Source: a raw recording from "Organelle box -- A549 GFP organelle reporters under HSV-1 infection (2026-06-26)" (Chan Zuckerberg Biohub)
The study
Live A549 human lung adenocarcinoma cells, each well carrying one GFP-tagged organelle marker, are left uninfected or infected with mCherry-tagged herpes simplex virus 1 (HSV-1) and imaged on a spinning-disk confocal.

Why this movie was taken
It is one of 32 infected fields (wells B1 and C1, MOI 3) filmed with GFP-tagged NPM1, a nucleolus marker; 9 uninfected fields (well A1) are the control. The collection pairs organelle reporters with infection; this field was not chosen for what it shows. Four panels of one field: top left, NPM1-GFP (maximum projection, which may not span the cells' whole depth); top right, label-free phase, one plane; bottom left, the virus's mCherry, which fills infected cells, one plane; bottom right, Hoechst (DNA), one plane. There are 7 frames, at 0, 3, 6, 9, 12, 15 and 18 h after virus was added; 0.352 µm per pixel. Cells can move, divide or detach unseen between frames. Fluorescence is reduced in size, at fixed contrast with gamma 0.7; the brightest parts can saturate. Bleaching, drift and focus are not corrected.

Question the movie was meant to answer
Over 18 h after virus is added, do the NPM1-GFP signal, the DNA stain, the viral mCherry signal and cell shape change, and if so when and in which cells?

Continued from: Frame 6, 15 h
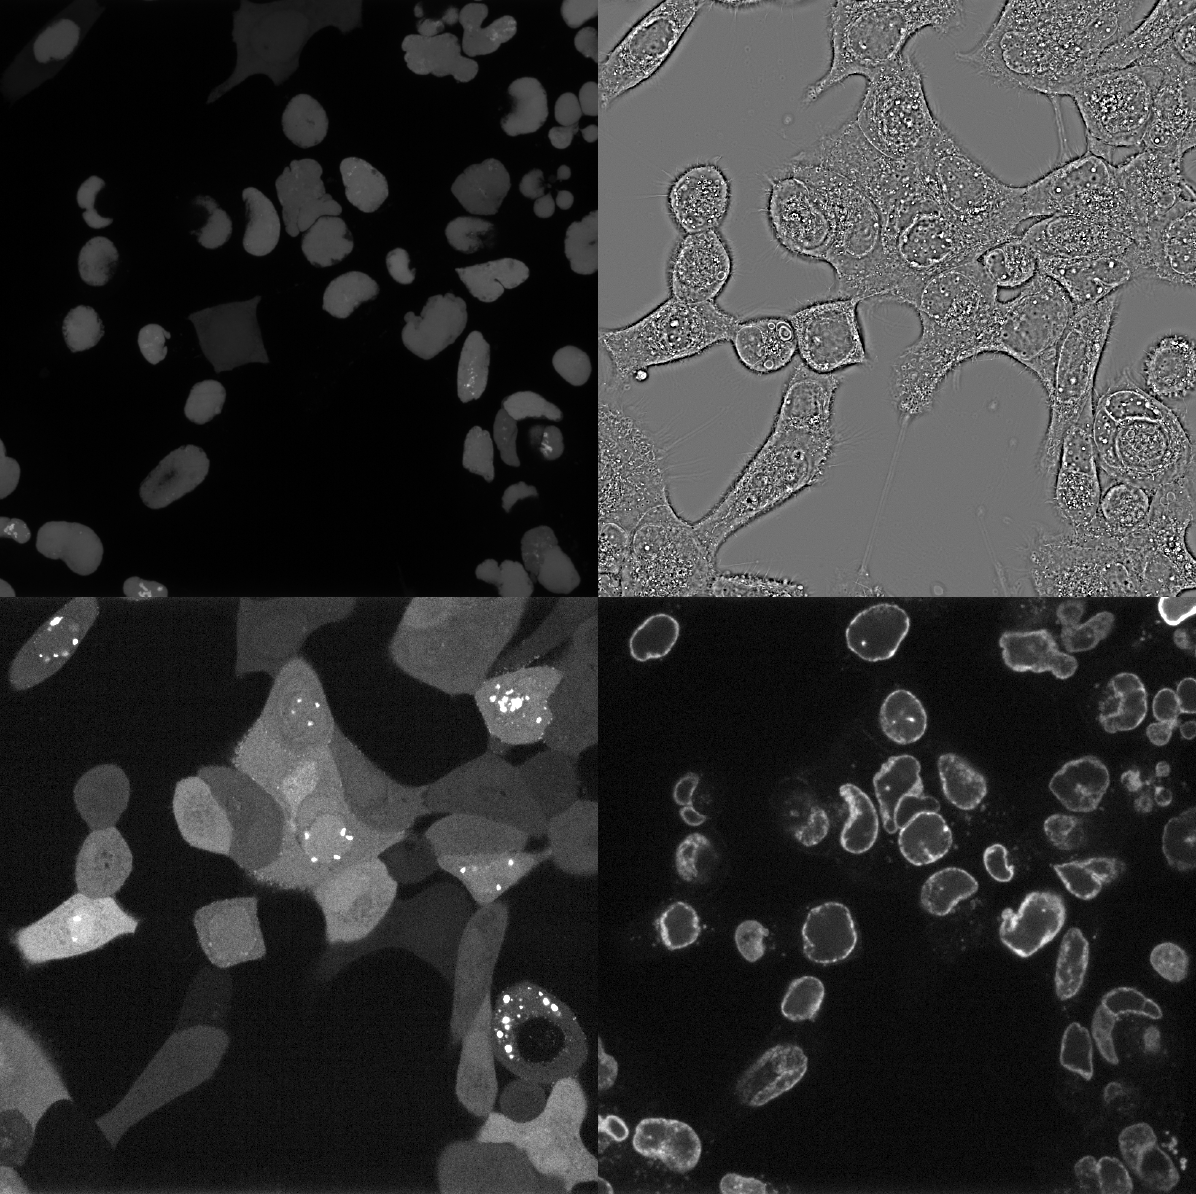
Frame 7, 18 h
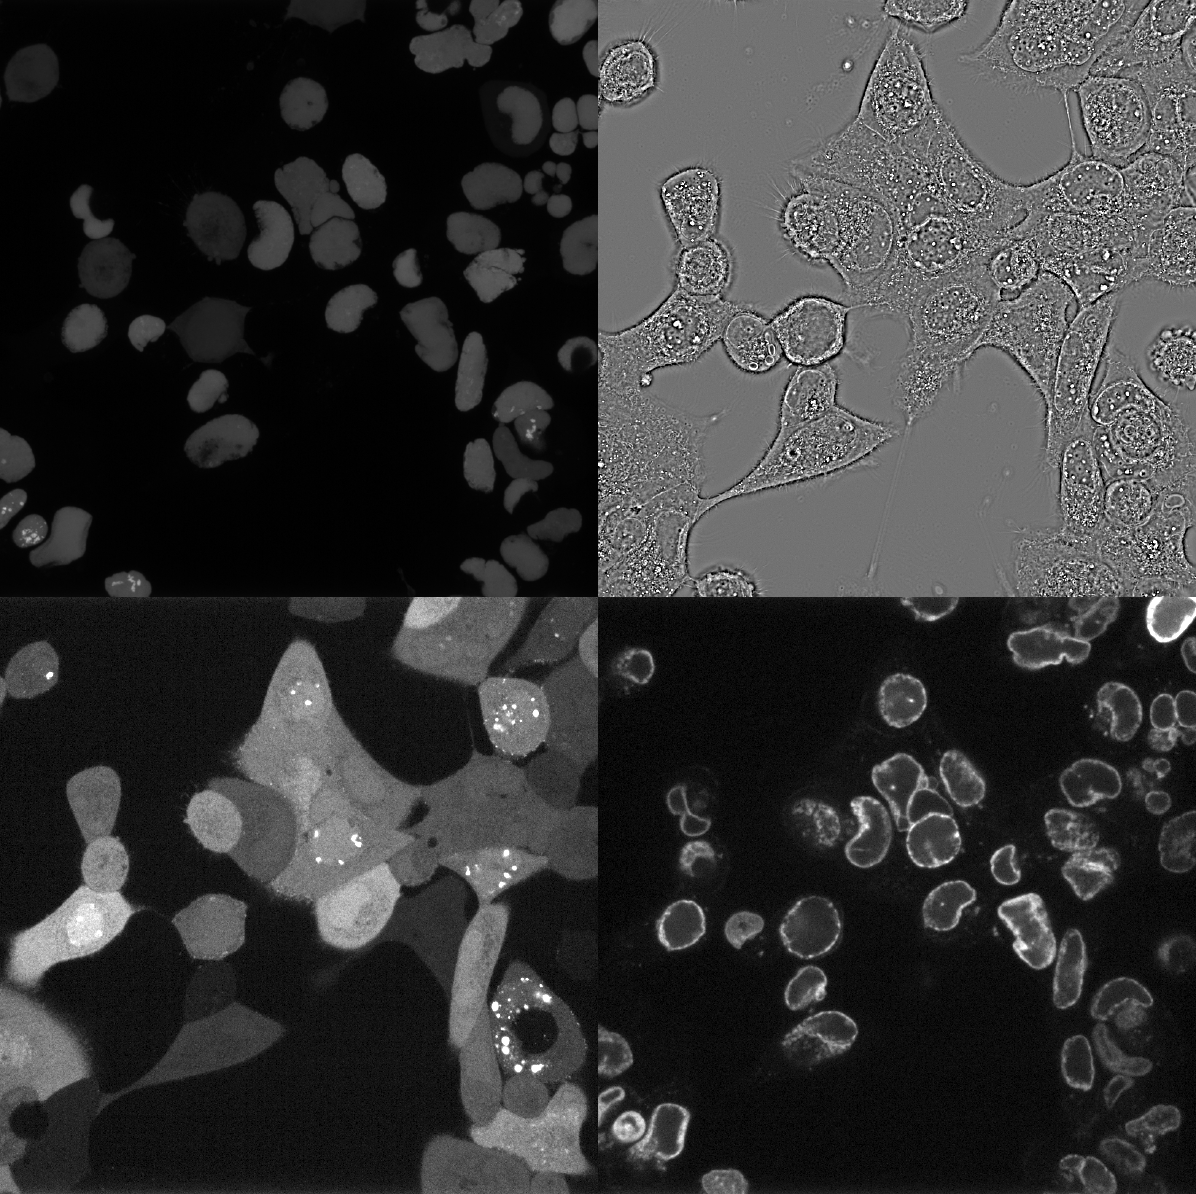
Nuclear retention of NPM1 now fails in more infected cells, making it a late step that usually follows chromatin margination and nucleolar loss. The rounded cell on the left of the central cluster and the lower cell of the left-hand pair had nuclear NPM1 at 15 h; both now carry it dimly throughout their bodies. The upper-left cell has rounded and its NPM1 has evened out. An upper-right cell with mCherry puncta seems caught midway, with NPM1 still brighter in its nucleus but now a cytoplasmic halo. In other work, HSV-1 impairs nuclear pores and the envelope, partly through its Us3 kinase (PMC6584977), so a leaky envelope is plausible, as is altered transport.

The left spindle cell still retains nuclear NPM1 while mCherry concentrates in its nucleus, again separating leakage from reporter level. The first infected cell remains compact, polygonal and attached, its footprint barely changed since 15 h. The rounded right-hand cell, mCherry-negative until now, turns faintly positive as its DNA dims and its nucleus curves around a dark pocket, so its rounding came well before detectable reporter.

Nucleoli persist in a few cells, including the enclosed lower-right nucleus. A nucleolated lower-left nucleus coincides with another mCherry-free disc, possibly a second cell-in-cell.

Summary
NPM1 condenses into the nucleolus's granular component while exchanging with nucleoplasm, so it reports nucleolar organisation. At 0 h most A549 nuclei held compact nucleoli and filled DNA, without viral mCherry. By 3 h many nucleoli had become lacy, and by 6 h the sheet had opened gaps around retracting cells. One central cell became clearly mCherry-positive at 6 h with marginated chromatin, and a second was barely detectable; about half the nuclei lay in positive cells by 9 h, and most by 12 h. HSV-1 replication compartments are known to displace chromatin (PMC6832731), and its UL24 protein to disperse NPM1 (B23) (PMC10535440). The hollow DNA rims and evening NPM1 fit this, although neither viral DNA nor UL24 was labelled. In the clearest sequence, the left spindle cell had marginated DNA while keeping lacy NPM1 at 9 h, then nearly even NPM1 at 12 h. mCherry puncta formed inside nuclei, as fine specks at 9 h and larger bodies from 12 h. Nuclear retention of NPM1 failed in the first infected cell at 9 h and in several others at 15–18 h. That cell rounded, partly regained corners and stayed attached, so leakage did not mean immediate detachment.

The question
Largely answered: all four readouts change, at different times in different cells. NPM1 loosens before mCherry (3 h), is nearly even in about a third of nuclei at 9 h, two-thirds at 12 h and four-fifths at 15 h, and leaks from some at 9–18 h. Strong DNA margination appears in one cell at 6 h, several at 9 h and about half the measured nuclei at 12 h; DNA-poor pockets can precede visible mCherry. mCherry rises from 6 h. Retraction is visible by 6 h, but rounding can partly reverse and can precede mCherry by hours. Three uninfected fields, all from one well, keep compact nucleoli and filled DNA throughout, and two other infected fields repeat the 3 h loosening. The uninfected sheets close their gaps and gain nuclei through division; nuclear number here stays near 40. The 3–6 h changes are therefore associated with infection rather than imaging alone. Nucleoplasmic NPM1 dims in uninfected cells too, so overall fading isn't specific. Three-hour gaps leave identities and event order uncertain.

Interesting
1. A nucleolated nucleus lies in an mCherry-free disc inside a lower-right infected cell at 12–18 h, flanked by crescent nuclei or lobes. It may belong to an engulfed cell shielded from virus, or to one that cannot express the reporter. Cell-in-cell is likely, shielding speculative. Three-dimensional membrane imaging and viral-protein staining would test both.

2. Loss of nuclear NPM1 does not track mCherry level: the left spindle cell is among the brightest yet retains it at 18 h. Envelope leakiness may depend on late egress steps, or nuclear transport may change. The mismatch is fairly secure, the mechanism unknown. An inert nuclear reporter and lamin imaging would help separate these.

3. Nucleoli loosen across much of the sheet by 3 h, before any reporter, in infected wells but not in the uninfected one. Incoming virus, early viral gene expression or another inoculum component could impair ribosome production. The change is secure, its cause uncertain. A UV-inactivated-virus well and a mock inoculum, with nascent rRNA labelling, would separate these.

